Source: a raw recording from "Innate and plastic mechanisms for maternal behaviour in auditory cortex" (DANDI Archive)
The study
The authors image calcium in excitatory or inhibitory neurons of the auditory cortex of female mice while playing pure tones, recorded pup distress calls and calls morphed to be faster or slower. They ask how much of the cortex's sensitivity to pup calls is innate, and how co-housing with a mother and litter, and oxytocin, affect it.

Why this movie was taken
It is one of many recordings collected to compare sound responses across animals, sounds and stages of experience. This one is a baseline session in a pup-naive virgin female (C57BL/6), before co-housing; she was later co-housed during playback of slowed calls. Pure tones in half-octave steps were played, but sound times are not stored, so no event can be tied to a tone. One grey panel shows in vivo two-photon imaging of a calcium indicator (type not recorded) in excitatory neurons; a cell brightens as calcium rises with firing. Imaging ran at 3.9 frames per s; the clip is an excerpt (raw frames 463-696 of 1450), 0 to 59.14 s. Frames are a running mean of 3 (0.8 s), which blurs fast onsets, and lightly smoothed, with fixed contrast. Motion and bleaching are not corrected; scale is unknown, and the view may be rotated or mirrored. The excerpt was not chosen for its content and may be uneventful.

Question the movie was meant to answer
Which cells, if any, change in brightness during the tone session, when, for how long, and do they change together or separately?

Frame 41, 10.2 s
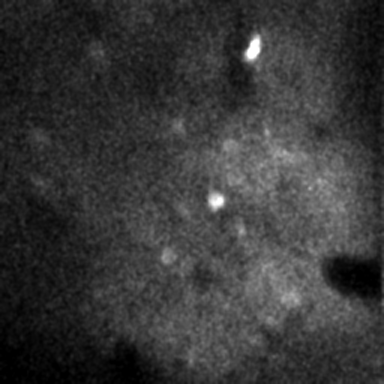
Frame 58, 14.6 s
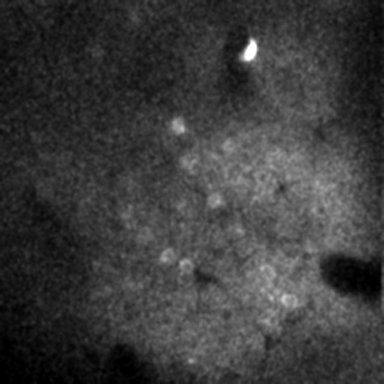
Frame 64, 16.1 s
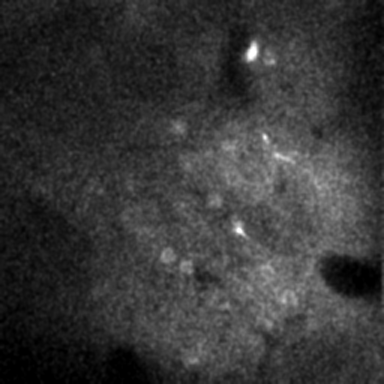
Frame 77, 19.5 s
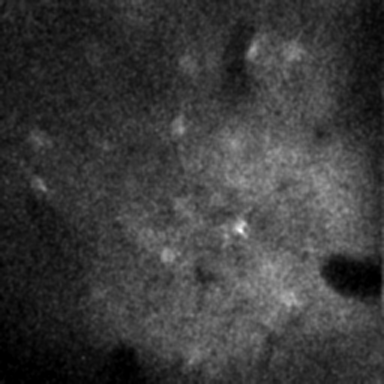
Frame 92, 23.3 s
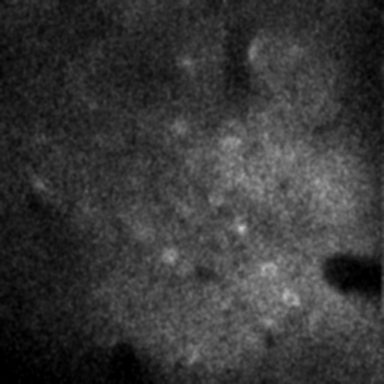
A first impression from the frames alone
Shared rises and some large onsets fall near a hidden clock of about 5 s. The frames and notes place whole-field neuropil rises near 4.6, 15.1, 20.0, 30.5, 35.6 and 40.2 s, roughly multiples of 5 s. The empty slot near 25 s holds the abrupt burst of the upper bright neuron, and the slot near 50 s holds the onset of the far-margin ringed neuron. Tones are normally given at fixed intervals, so (inference) this could be the unrecorded trial clock, with each tone recruiting either broad input or one well-tuned cell. The alternatives are an intrinsic slow rhythm, periodic animal movement, or chance. Counter-evidence already exists: rises at 2.0 and 22.5 s, the elongated structure's onset near 8 s and the bursts near 38, 42 and 44 s lie off the grid. The 35.6 s rise coincides with tissue slip, and the grid was picked after the fact.

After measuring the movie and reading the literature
Background glow reveals likely five-second tone clock
In three of three tone recordings (three mice), and none of three pup-call recordings, the faint calcium signal between cells rises about every 5.1 s at nearly the same point of the frame count, which probably marks the unsaved tone times; the cells' own large bursts do not measurably follow it.

Neurons in auditory cortex sit in a mesh of axons and dendrites, the neuropil, whose calcium signal averages many processes. The sound times of this session were not saved. Does the tissue reveal them? No stored times, silent session or readable source paper could test this directly, so what follows is a pattern plus an inferred cause.

The pattern is firm in the main movie. Counted in raw frames, the neuropil rises after nearly every multiple of 20 (5.12 s), in 10 of 11 cycles, by 4.2% on average. The cycle survives a search over periods (p=0.009), removal of the slow-trend filter, masking of cells and removal of estimated movement. A vessel barely brightens, and each rise has its own spatial pattern. Running averages cannot make such a cycle. It is not perfect: one cycle near 45 s is missing, there are off-grid rises at 2.0 and 22.5 s, and a half-period component is strong.

If sound and imaging start together, other tone recordings should show the cycle at the same frame count. With period and phase fixed beforehand, both did, more weakly: 9 of 11 cycles in NV77 and 10 of 11 in NV63 (p=0.015 and 0.048). So the cycle is in 3 of 3 tone movies. It was in 0 of 3 pup-call movies, one from the same mouse, where planted half-sized cycles were mostly found. The joint period is 20.02 frames. Weaknesses: NV77 would not have revealed it unaided, NV63 peaks about two frames early, and 13 of 400 alignments fit as well as the true one. A tone clock is the best account, at about 83%. Whether sound acts directly or through arousal or small movements is untested.

The somatic half of the claim fails. The upper bright neuron at 24.8 s and the ringed neuron at 50.2 s start on the beat, but both also start off it, as do the central cell and the elongated body. In the main movie 5 of 18 hand-listed onsets fall on the beat where 2.7 are expected (p=0.12). Allowing for co-firing, automated onsets are not locked in 0 of 3 exceptions: p=0.92, 0.084 and 0.33 in the three tone movies. My earlier, stronger values for the other two mice did not survive that control. Weak locking remains possible.

The nearest opened paper used half-octave tones 4-6 s apart, and neuropil effects on tuning are described, so the biology is ordinary. What is left is practical: a probable schedule for three archived sessions, easily tested on their full 1450 frames.

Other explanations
1. Intrinsic slow rhythm (about 7%). For: call movies also fluctuate slowly. Against: near-common period and frame phase in three mice, absent from the call session of the same mouse.
2. Movement or arousal independent of tones (about 4%); tone-evoked movement or arousal would keep the clock but change the mechanism and is not excluded. For: NV63 x shift correlates -0.5 with the signal. Against: removing shifts leaves 4.2, 2.2 and 1.4%. Axial movement and behaviour cannot be measured.
3. Laser, detector or acquisition cycle (about 2%). For: change nearly proportional to brightness. Against: vessel, differing trial maps, absence in call movies; the vessel test rests on two matched patches.
4. Chance (about 4%). Against: searched p=0.009 in the main movie, then pre-fixed tests in two mice (Fisher p=0.006). For somatic onsets, chance suffices.

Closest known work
Nearest: PMC7331716 (opened): mouse auditory cortex, two-photon imaging, half-octave tones 4-6 s apart. Same: tone spacing and an interval range containing 5.12 s. Differs: timing known, neuropil subtracted. Left as new: only the probable timing of these three archived sessions.
PMC7269667 (opened): neuropil can shift apparent best frequency and add an appearance of tonotopic order; known timing, mice at 0.65 Hz.
PMC5614559 (opened): tone responses of thalamic axons in mouse auditory cortex; a different labelled population.
PMC8387235 (opened): maternal behaviour; tones at 0.5-1 Hz to locate cortex; not the same.
PMC9905016 (abstract only): sound-evoked visual cortex activity predicted by small movements; a caution for rival 2.

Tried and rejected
First named-cell traces were offset by the label strip and are void; redone in a check. Dim-region percentages could not exclude gain, so vessel and map tests were added. Somatic locking in NV77 (p=0.005) and NV63 (p=0.03) with cells shifted independently was withdrawn: with co-firing preserved, p=0.084 and 0.33. A 5.00 s period with phase shared from frame 0 explains 0.02 of variance against 0.16 at 20 frames, but in NV63 alone 0.26 against 0.28, so single clips do not fix the period. A 40-frame clock in call movies appeared only in NV108 day 1 (p<0.002), with overall inconsistent phases; not claimed.
Processing: a running mean of 3 (5 in NV63) frames and smoothing blur onsets but cannot create a 20-frame cycle. The slow-trend filter could favour such periods; dropping it did not remove the effect. Excerpts start at different frames, yet align in absolute count. Heavier averaging in the NV108 movies lowers sensitivity, checked by planted signals. No repeated frames; 0.03% of pixels saturated.

